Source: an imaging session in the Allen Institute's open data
# In a mouse that ignored its task, visual cortex interneurons came to respond to missing images

This mouse was meant to lick for water whenever a picture changed. It did so once in 354 chances, and spent the hour shuffling on its wheel or sitting still. Its inhibitory neurons changed over that hour all the same. In the first ten minutes, a picture that failed to appear left their average activity almost untouched. In the last ten, a missing picture moved that average further than a new picture did. Responses to absent stimuli are often studied in animals working for reward. Here one grew while the animal earned essentially nothing.

The idle hour also exposed something that steady running would hide. To these cells, a pause between steps, a long rest, and the first steps after a rest are three different conditions, and the cells nearest the brain surface distinguish them most sharply.

## The circuit and the experiment

Inhibitory neurons control when, and in which compartment, cortical pyramidal cells can be excited. From other work, parvalbumin (PV) cells inhibit cell bodies and somatostatin (SST) cells inhibit dendrites. VIP cells mainly inhibit SST cells and are inhibited by them in return. Layer 1 holds further types, including neurogliaform cells, which act on the dendritic tufts where long-range feedback arrives.

In this six-month-old male, inhibitory neurons of all classes carried the calcium indicator jGCaMP8s. The recording followed 582 of them, 9.5 times a second, in a patch of primary visual cortex 400 µm wide. Eight planes spanned 33 to 326 µm in depth; I treat the top two as layer 1. The classes were not separately labelled, so any assignment of a cell to a class is a guess. Activity is given as ΔF/F, the percentage change in a cell's fluorescence from baseline.

After five minutes of grey screen, natural images flashed for an hour, 250 ms on and 500 ms off. One of eight images repeated until it changed, which happened 359 times, and 204 flashes were omitted. Five more minutes of grey and five of a film followed. The images were the protocol's second set. This stage normally follows an earlier session with them, but how often this mouse had seen them is not recorded.

Only 18 licks were registered, although the sensor could have missed others. All six rewards, five of them free, came in the first five minutes of flashes. The mouse never really ran. It made 380 bouts of stepping, typically 1.8 s long and covering 3.5 cm. These clustered in restless periods, with pauses of a few seconds between bouts. The restless periods were separated by still spells of up to 219 s.

## 1. The response to a missing image grows nearly fourfold

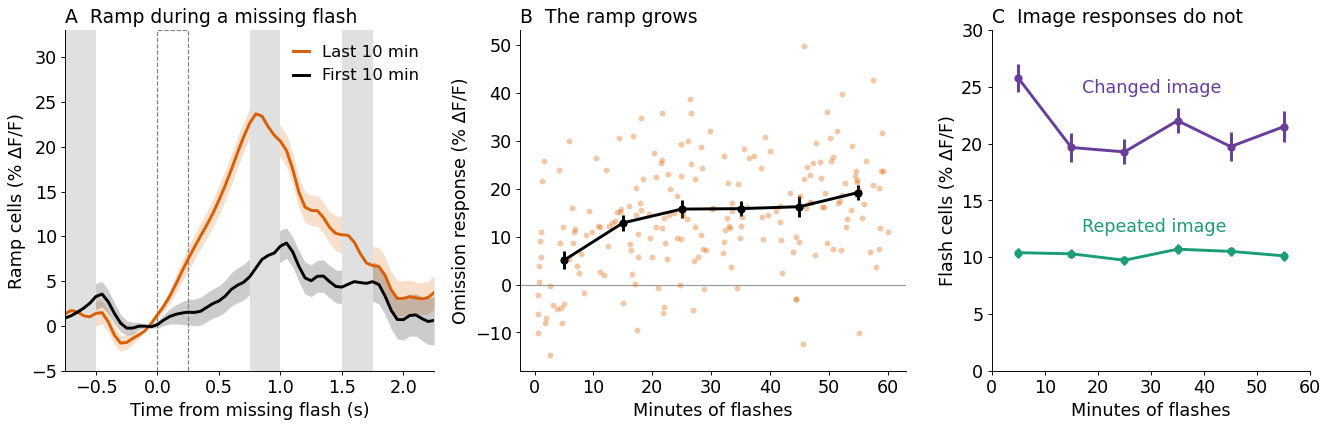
When a flash was omitted, 345 cells (59%) climbed steadily until the next image arrived. I call them ramp cells. Their omission response, the extra rise by about 0.6 s after the flash was due, averaged 5% ΔF/F in the first ten minutes, 13% in the next ten and 19% in the last ten (panels A and B; grey bars mark flashes). In the first five minutes it could not be told from zero. Averaged over all 582 cells, with no selection, it went from 1% to 12%. The first 34 omissions significantly excited 44 cells, and the last 34 excited 267.

The cells did not simply become more responsive to everything. The 102 cells that answered repeated images strongly, by more than 5% ΔF/F, I call flash cells. They gave 10% at the start and 10% at the end, and their response to a changed image fell from 26% to about 21% (panel C).

Most of the growth came in the first twenty minutes, and movement does not account for that part. With the wheel stationary, the omission response still rose from 3% to 19% over the hour. It grew 3.6-fold when all the glow from surrounding tissue was subtracted. The later creep, however, can be explained by the mouse resting more. After the first ten minutes, the response averaged 19% in quiet periods and 13% in restless ones, with no further trend in either.

Garrett and colleagues (2020, eLife) found that VIP cells ramp during omissions of familiar images but hardly at all with novel ones. They left open whether that switch requires reward and active performance. Here a ramp emerged with almost none of either, but the images were probably not new, so it may be the return of a response acquired on earlier days. Fading attention could also explain it: the first five minutes were the only time the mouse received water or measurably reacted to changes, and the pupil was not available. Whatever the cause, ramp cells are too numerous here for VIP cells to be the likely whole story.

## 2. The ramp looks like release from suppression

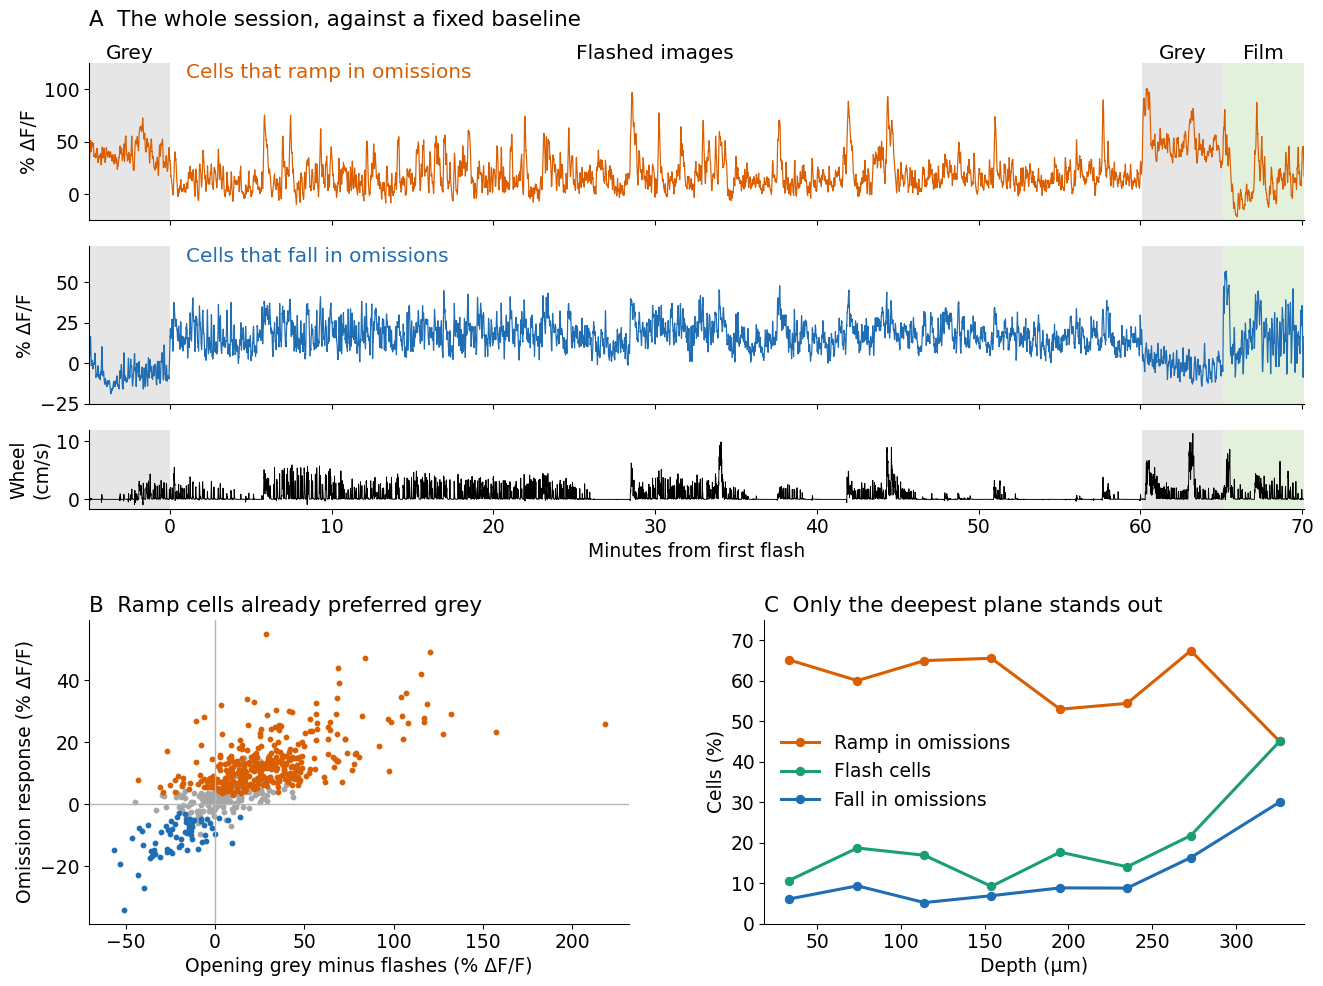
A response to an omission could signal a broken prediction, or it could be what a cell does whenever the screen stays blank. Most of the evidence here favours the second reading. Late in the hour, the ramp began about 0.25 s before the missing flash was due and passed through that moment without a jump. Nitzan and Buzsáki (2025, Science Advances) saw similarly uninterrupted ramps in the spiking of visual cortical neurons.

The same cells stayed active on grey for minutes, when no flash was imminent (panel A, with each cell's baseline held fixed across the session). In pauses between steps, ramp cells averaged 36% ΔF/F on the opening grey, 6% during early flashes, 17% during late flashes, 42% on the closing grey and 4% during the film. A cell's preference for the opening grey, before that day's first flash, predicted its later omission response (rank correlation 0.73; panel B). When the flashes finally ended, ramp cells rose from 18% to over 80% within seconds, while the wheel barely moved, and settled to about half that within a minute.

The blank screen needed no help from movement or from recent images. While the mouse sat still on the opening grey, ramp cells averaged 36%, against 14% when it sat still during flashes. Their level on grey thus changed little over the session, while their level during flashes more than doubled. My guess is that the suppression left by each image comes to wear off faster, so that a single missing flash is enough to reveal the release.

Suppression by single flashes was visible in only a minority. Each repeated image lowered the signal in 73 cells, by a median of 2% ΔF/F, and 55 of these were ramp cells. About half of the ramp cells instead gave a brief rise of similar size, so images seem to excite them briefly while holding down their sustained activity. A separate group of 65 cells, most of them flash cells, behaved as the mirror image of the ramp cells. They fell during omissions and sat 5–9% below baseline on grey, against 13% above it during flashes and 9% above it in the film.

A plausible mechanism is mutual inhibition. VIP and SST cells have opposite contrast preferences, with VIP cells suppressed by strong stimuli (Millman and colleagues, 2020, eLife). Image-driven inhibitory cells could hold ramp cells down and release them when the picture goes. Loss of excitation could produce the same calcium signal, and this recording cannot separate the two.

## 3. The cells report the changes that the mouse ignores

Strong image drive was confined to a minority of cells, concentrated at the bottom of the imaged volume. Flash cells made up 46% of the plane at 326 µm and 14% of the planes above it (panel C of the figure above). They began to rise about 50 ms after image onset and peaked near 0.3 s, with the same timing early and late in the hour. The deepest plane is probably near layer 4, where thalamic input strongly drives PV cells.

A changed image reached far more cells. It evoked a larger response than a repeat in 431 cells and a smaller one in none. Flash cells doubled their response, from 10% to 21% ΔF/F, and ramp cells went from 1% to 6%. A single flash's population pattern distinguished a change from the preceding repeat on 83% of held-out trials, against 50% by chance. It identified which of the eight images had just appeared on 97% of changes. Even in long stillness, changes could be read out 82% of the time.

Adaptation probably explains much of this: a new image arrives through inputs that have been resting. In keeping with that, the same old image evoked 16% in flash cells after an omission had given it a longer break.

The mouse's failure was thus not for lack of a signal in visual cortex. At first it even seemed to notice the changes. In the first five minutes, it began stepping within about a second of 12 of the 26 changes that found it stationary, against 11% of repeats. For the rest of the hour that reaction was gone (17% against 15%), while the cells went on reporting the changes.

## 4. A few centimetres of stepping excite almost every cell

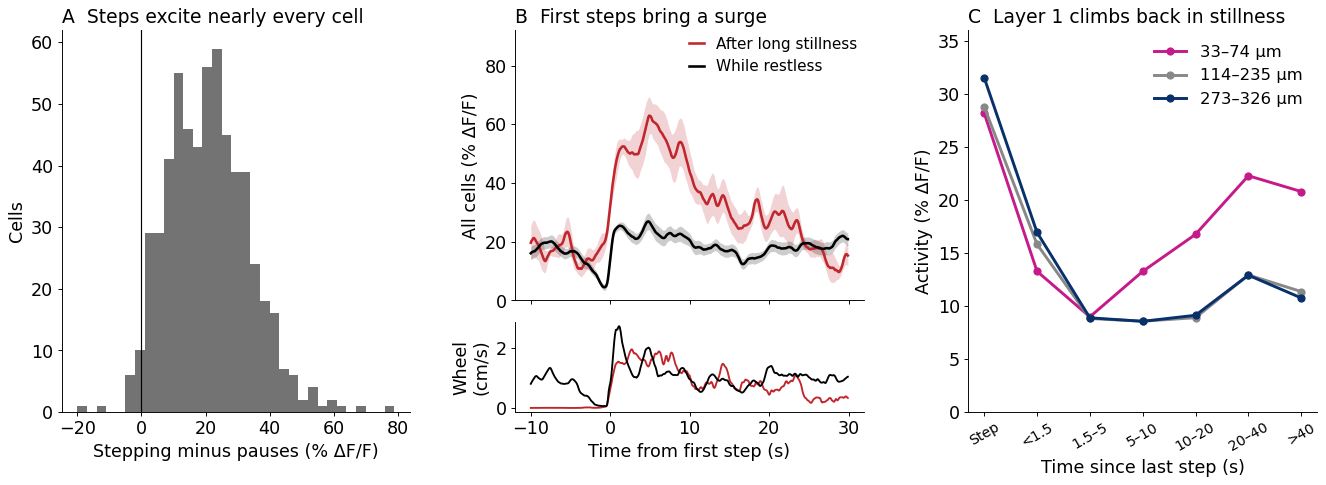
Although the mouse averaged only 0.6 cm/s, stepping was a powerful input. Compared with the pauses between bouts, 539 cells (93%) were significantly more active and only four were less active (panel A). The median increase was 21% ΔF/F, as large as a flash cell's response to a new image. Ramp cells gained more than flash cells, 24% against 15%.

Stepping also changed how individual cells answered images. Among the 102 flash cells, the rise and fall with each repeated image grew significantly in 63 and shrank in nine. The median gain was 1.5-fold, with most cells between 0.9 and 2.3. Image identity could be read from 84% of flashes during steps and 72% during pauses.

Movement of the brain is an unlikely cause. It should brighten some cells and dim others, and about half of the rise was already complete when the wheel began to turn. The probable source is a central signal that accompanies the decision to move, such as acetylcholine, together with increased local excitation. Such broad recruitment fits poorly with a simple scheme in which movement silences one large inhibitory class to free pyramidal cells.

## 5. The first steps after a rest set off a surge

Six times during the flashes, the mouse moved after more than a minute of stillness. The population then rose by 39% ΔF/F over the next eight seconds. Bouts covering a similar distance during restless periods raised it by only 14% (panel B). Each of the six surges exceeded at least seven of its eight best-matched bouts, and 391 cells rose in all six. Activity peaked after about five seconds and had subsided by about 25 s.

The contrast was greatest in layer 1, at 45% against 12%. In the two deepest planes it was 32% against 17%. Superficial inhibition therefore seems to reflect how far the animal's state has shifted, beyond how far its legs have moved. Six events is a small sample, and some vigorous bouts in restless periods also produced large peaks.

In other mice, noradrenergic axons in cortex become active around the start of walking and then fade, whereas cholinergic axons stay active throughout (Reimer and colleagues, 2016, Nature Communications). A burst of noradrenaline on rousing is a plausible cause of the surge, but neither transmitter was measured here.

## 6. Layer 1 is quietest between steps, and climbs back at rest

If inhibition simply followed arousal, it would be highest during steps, lower in pauses and lowest in long stillness. Layer 1 broke that order. Its cells averaged 28% ΔF/F during steps, dropped to 9% in pauses and returned to 20% in long stillness, recovering over 20 to 40 s (panel C). The deepest two planes gave 32%, 8% and 11%.

Stillness was commoner late in the hour. Allowing for slow drift reduced the layer 1 excess from 11% to 8% ΔF/F and removed the average excess at other depths. With that allowance, 53 of the 141 layer 1 cells (38%) were significantly more active in stillness than in pauses, compared with 19% of deeper cells. Of those 53, 48 were also excited by steps, so the same neurons were high at both extremes. Only two layer 1 cells were significantly less active in stillness than in pauses, against 39 deeper cells.

The layer 1 excess survived subtraction of the surrounding glow. It was not constant, however: it appeared in six of eight still spells when each was compared with nearby pauses, and was absent in the long spells of the last ten minutes.

Stillness also had a loose rhythm. In the seven longest spells, the population swelled and sank about every three to four seconds (0.25–0.37 Hz), nearly in phase at all depths. The rhythm remained after stimulus responses were removed and was present on the opening grey screen, so the flashes did not create it. It suggests a drowsy, synchronized cortex, though sleep was not monitored and a vascular contribution is possible.

Bugeon and colleagues (2022, Nature) found that some putative neurogliaform and layer 1 VIP subtypes are most active in synchronized rest. In their data, alert immobility generally lay between rest and running. The dip seen here needs something more. My guess is two opposing influences: a fast excitation with each step, and a slower suppression that lasts tens of seconds after it.

## 7. A few cells follow the animal's state to extremes

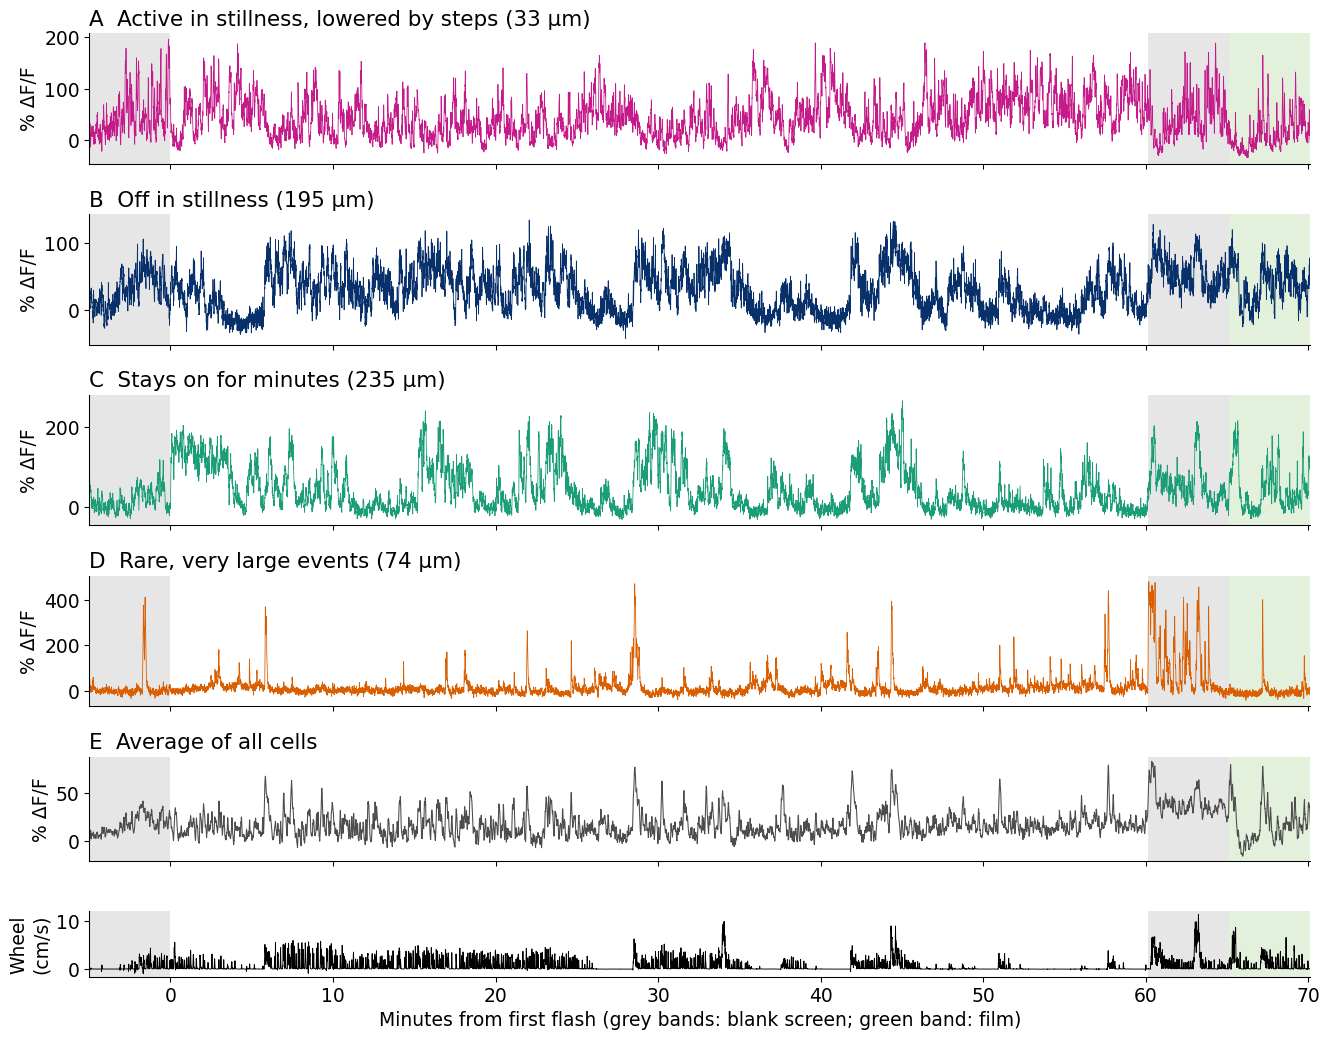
Some individual neurons, picked as extremes, departed far from these averages. One layer 1 cell reversed the usual order entirely, averaging 26% ΔF/F during steps, 44% in pauses and 76% in stillness (A). The tissue around it brightened during steps, so its signal was its own. A cell at 195 µm did the opposite, with 55%, 24% and −1% (B). Between them, these two track the animal's slow cycles of restlessness even while the wheel is stationary. Opposite receptors for the same neuromodulator would be a simple explanation.

A cell at 235 µm switched on within two seconds of the first flash and stayed on for 216 s, at about 130% ΔF/F, although it gave no average response to individual repeated images (C). It later held two more plateaus longer than 100 s, both in restless periods. Another, at 74 µm, usually sat near 5% but erupted 14 times to between 300% and 480%, for 3 to 29 s at a time (D). Seven of these eruptions fell in the five minutes of closing grey. Its four episodes during the flashes all coincided with large surges of the whole population (E), three of them as the mouse roused from rest.

That timing suggests cells that respond steeply once a shared arousal input passes a threshold. Some interneurons, particularly neurogliaform cells, can also keep firing after their input stops (Suzuki and colleagues, 2014, Frontiers in Cellular Neuroscience). Such persistent firing might prolong these events, but sustained input would look the same in a calcium recording.

## What this session adds

In this one mouse, a minority of inhibitory cells, densest in the deepest plane, followed the pictures steadily for an hour. A majority preferred a blank screen from the outset, and within about twenty minutes, without task performance, a single missing flash was enough to raise their activity. Movement and rest acted on both groups, with effects as large as those of the images. The practical consequence is that neither a grey screen nor a stationary animal is a neutral baseline for cortical inhibition. Grey leaves most of these cells more active than pictures do, and what they do in a stationary animal depends on how recently it moved. Whether the growth of the omission response is learning, slow adaptation or fading attention needs other sessions, with pupil measurements and identified cell types.

